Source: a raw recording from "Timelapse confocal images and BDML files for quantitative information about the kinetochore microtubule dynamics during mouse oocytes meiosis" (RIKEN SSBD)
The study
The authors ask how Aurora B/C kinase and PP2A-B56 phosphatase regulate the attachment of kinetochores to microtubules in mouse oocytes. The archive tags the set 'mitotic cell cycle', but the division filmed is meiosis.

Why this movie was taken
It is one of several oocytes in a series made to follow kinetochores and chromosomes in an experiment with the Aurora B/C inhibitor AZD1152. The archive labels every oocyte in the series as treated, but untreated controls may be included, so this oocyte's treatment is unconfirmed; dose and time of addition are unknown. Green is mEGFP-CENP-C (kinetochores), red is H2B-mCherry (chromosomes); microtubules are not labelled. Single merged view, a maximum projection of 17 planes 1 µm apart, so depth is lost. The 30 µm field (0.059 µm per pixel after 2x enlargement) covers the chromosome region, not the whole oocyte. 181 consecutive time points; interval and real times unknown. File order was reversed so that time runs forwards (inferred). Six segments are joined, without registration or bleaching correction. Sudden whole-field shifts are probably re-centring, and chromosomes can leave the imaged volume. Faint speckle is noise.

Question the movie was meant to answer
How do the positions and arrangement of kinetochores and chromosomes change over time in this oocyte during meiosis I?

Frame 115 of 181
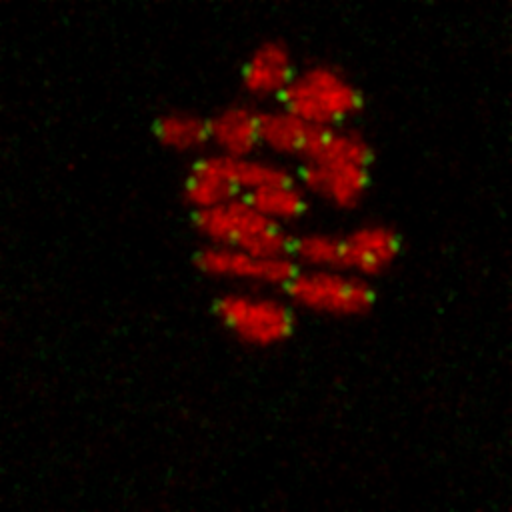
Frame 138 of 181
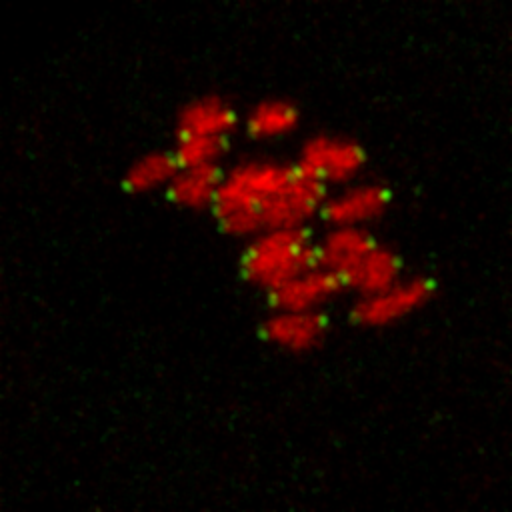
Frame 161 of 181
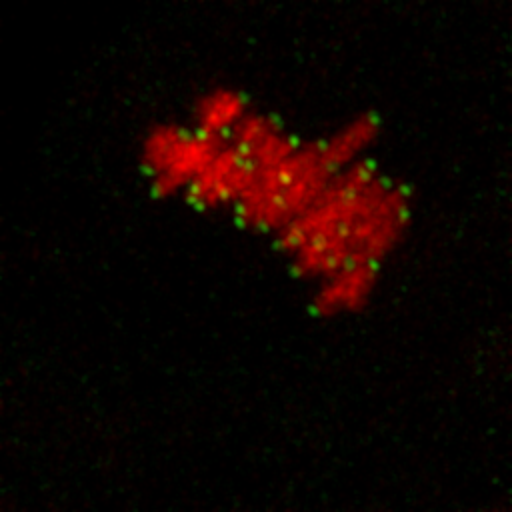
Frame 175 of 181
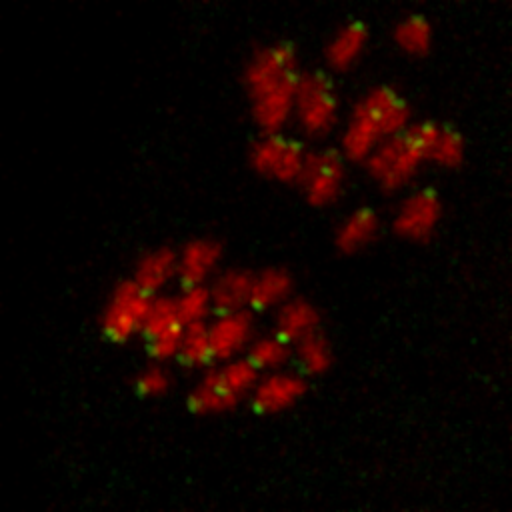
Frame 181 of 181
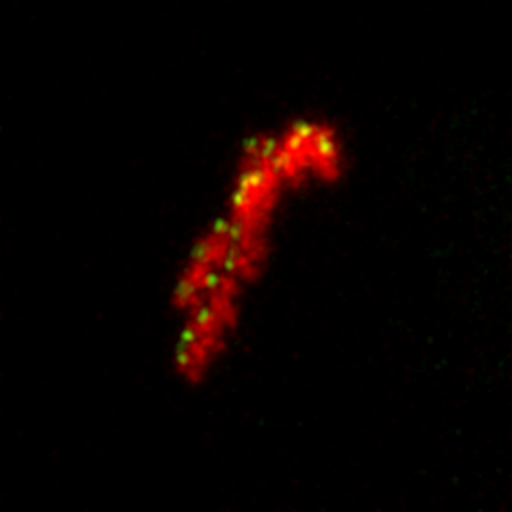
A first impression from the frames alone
The surviving set ends with its plate nearly parallel to the earlier separation axis, implying a large fast turn. Frames: at frame 175 the line joining the two groups runs roughly along the axis inferred from the frame 170 bivalents. By frame 181 the long dimension of the remaining plate lies almost along that same direction, with CENP-C concentrated along one long face, though a plate should lie across its spindle axis. Inference: the set or whole spindle turned by very roughly 80-100 degrees within about six frames, much faster than the gradual turning before anaphase. Causes could be spindle rotation during polar body extrusion, rolling of the oocyte, or collapse of one half-spindle. The notes mention curving but not this turn.

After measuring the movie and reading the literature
Separating egg chromosomes swing round during division
Just after the chromosomes of one mouse egg cell separate, both groups swing together by about 70 degrees within two frames, and dim background light suggests that they turn relative to the nearby cell edge, which is known behaviour when an egg expels a polar body.

Two limits come first. No membrane, microtubule or depth information exists, so rotation of the spindle inside the egg cannot be proved, and its cause is untested. The turn is also one event in one oocyte: neither of the two other oocytes that reach anaphase repeats it clearly.

The turn itself is seen. The final plate does lie along the earlier separation axis (60 against 55 degrees), but the axis had already moved, from 55 to 14 to about -14 degrees over frames 175-177. CENP-C, which marks the pole-facing side, moved with it: 223, 187 and 158 degrees in the retained group, and 58 then 11 degrees in the departing group. The two groups kept facing opposite ways, so a single bipolar structure turned, by about 65-75 degrees. Before anaphase no two successive steps exceeded 20 degrees. The 177 axis uses only a sliver of the second group.

The later turn of the plate's outline is less secure. CENP-C direction moves only about 10 degrees after 177, while the outline and rigid registration go on for about 45-50 degrees as the plate narrows. I read this as tilt or reshaping, which the projection could produce by itself. The first reader's 80-100 degrees therefore describes the outline, not the axis. At the end the plate lies across its CENP-C direction, as a plate should.

Rolling of the egg was tested with the dim background, which fades towards one side as at a cell edge. From 175 to 177 the angle between separation axis and fade direction fell from 70-79 to 3-4 degrees in both channels; artificially rotated frames showed that rolling would have been detected. Against this, before frame 174 red and green disagree, so I withdraw the statement that the spindle first lay parallel to the edge. In another oocyte the edge and chromosomes turned together, so rolling does seem to occur in this set. Background around the retained group falls to almost nothing, while the departing group is still surrounded by it; the retained group is therefore probably, not certainly, the polar-body set.

Rotation to perpendicular is established for the second polar body (PMC3179692, PMC8448345). For meiosis I, PMC6168559 cites and disputes a 90-degree turn after anaphase and describes non-perpendicular spindles that give polar bodies. What remains new is one measured example. The source paper could not be opened.

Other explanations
1. Rolling of the whole oocyte, alone or combined with re-centring, ~20%. For: outlying bivalents move with the plate in 120713_L11, and edge and chromosomes turn the same way in 120716_L11. Against: at 175-177 the fade direction does not follow. Following a curved edge changes its normal, but by an estimated 20 deg for a 15 um shift on a cell of about 40 um radius (established size; inference). Out-of-plane rolling is not excluded.
2. Projection tilt alone, ~10%. For: sets look broad and partly face-on at 174-175 and edge-on by 181; an in-plane angle is inflated when an axis points partly in depth. Against: projected separation is already 14.3 um at 175 and both polarities turn. Tilt probably explains the late outline turn.
3. One plate turning alone or half-spindle collapse, ~3%. Against: the other set turns as well and separation grows.
4. Camera rotation, seam or time order, ~2%. Against: the background does not rotate with the sets and there is no outlier frame difference. That no seam falls here is inferred from segment length.

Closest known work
Nearest opened: PMC6168559 (passages read), mouse oocyte meiosis I. Its introduction says some findings (Elbaz 2010, not opened) suggest that a parallel MI spindle rotates through 90 deg following anaphase, and calls parallel orientation at odds with pole-first migration. Its Fig. 8 caption describes cortical non-perpendicular spindles that give extreme asymmetry if they migrate and protrude; the figure was not seen. Same: stage and process. Different: orientation is scored in the frame before anaphase; no CENP-C polarity measure of a turn in the passages read.
PMC3179692 (passages read): anaphase II spindle rotates to perpendicular, by cap protrusion and unilateral furrow; meiosis II.
PMC8448345 (passages read): RhoA/Cdc42 mechanism and 3D tracking in anaphase II; meiosis II.
Left as new: only one measured example in meiosis I, using kinetochore polarity.

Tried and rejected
Plate long axis as spindle direction: keeps turning after CENP-C polarity has nearly stopped. Structure-tensor texture after anaphase: low coherence, not used. Global CENP-C offset: noisier than the local one, which is near zero before anaphase as it should be. Claim that the spindle was parallel to the edge before anaphase: withdrawn, red and green backgrounds disagree. Background fit in 120713_L11: R2 mostly below 0.2 up to frame 89, uninformative. Whether the retained set ends in the polar body: cannot be tested without a membrane label.

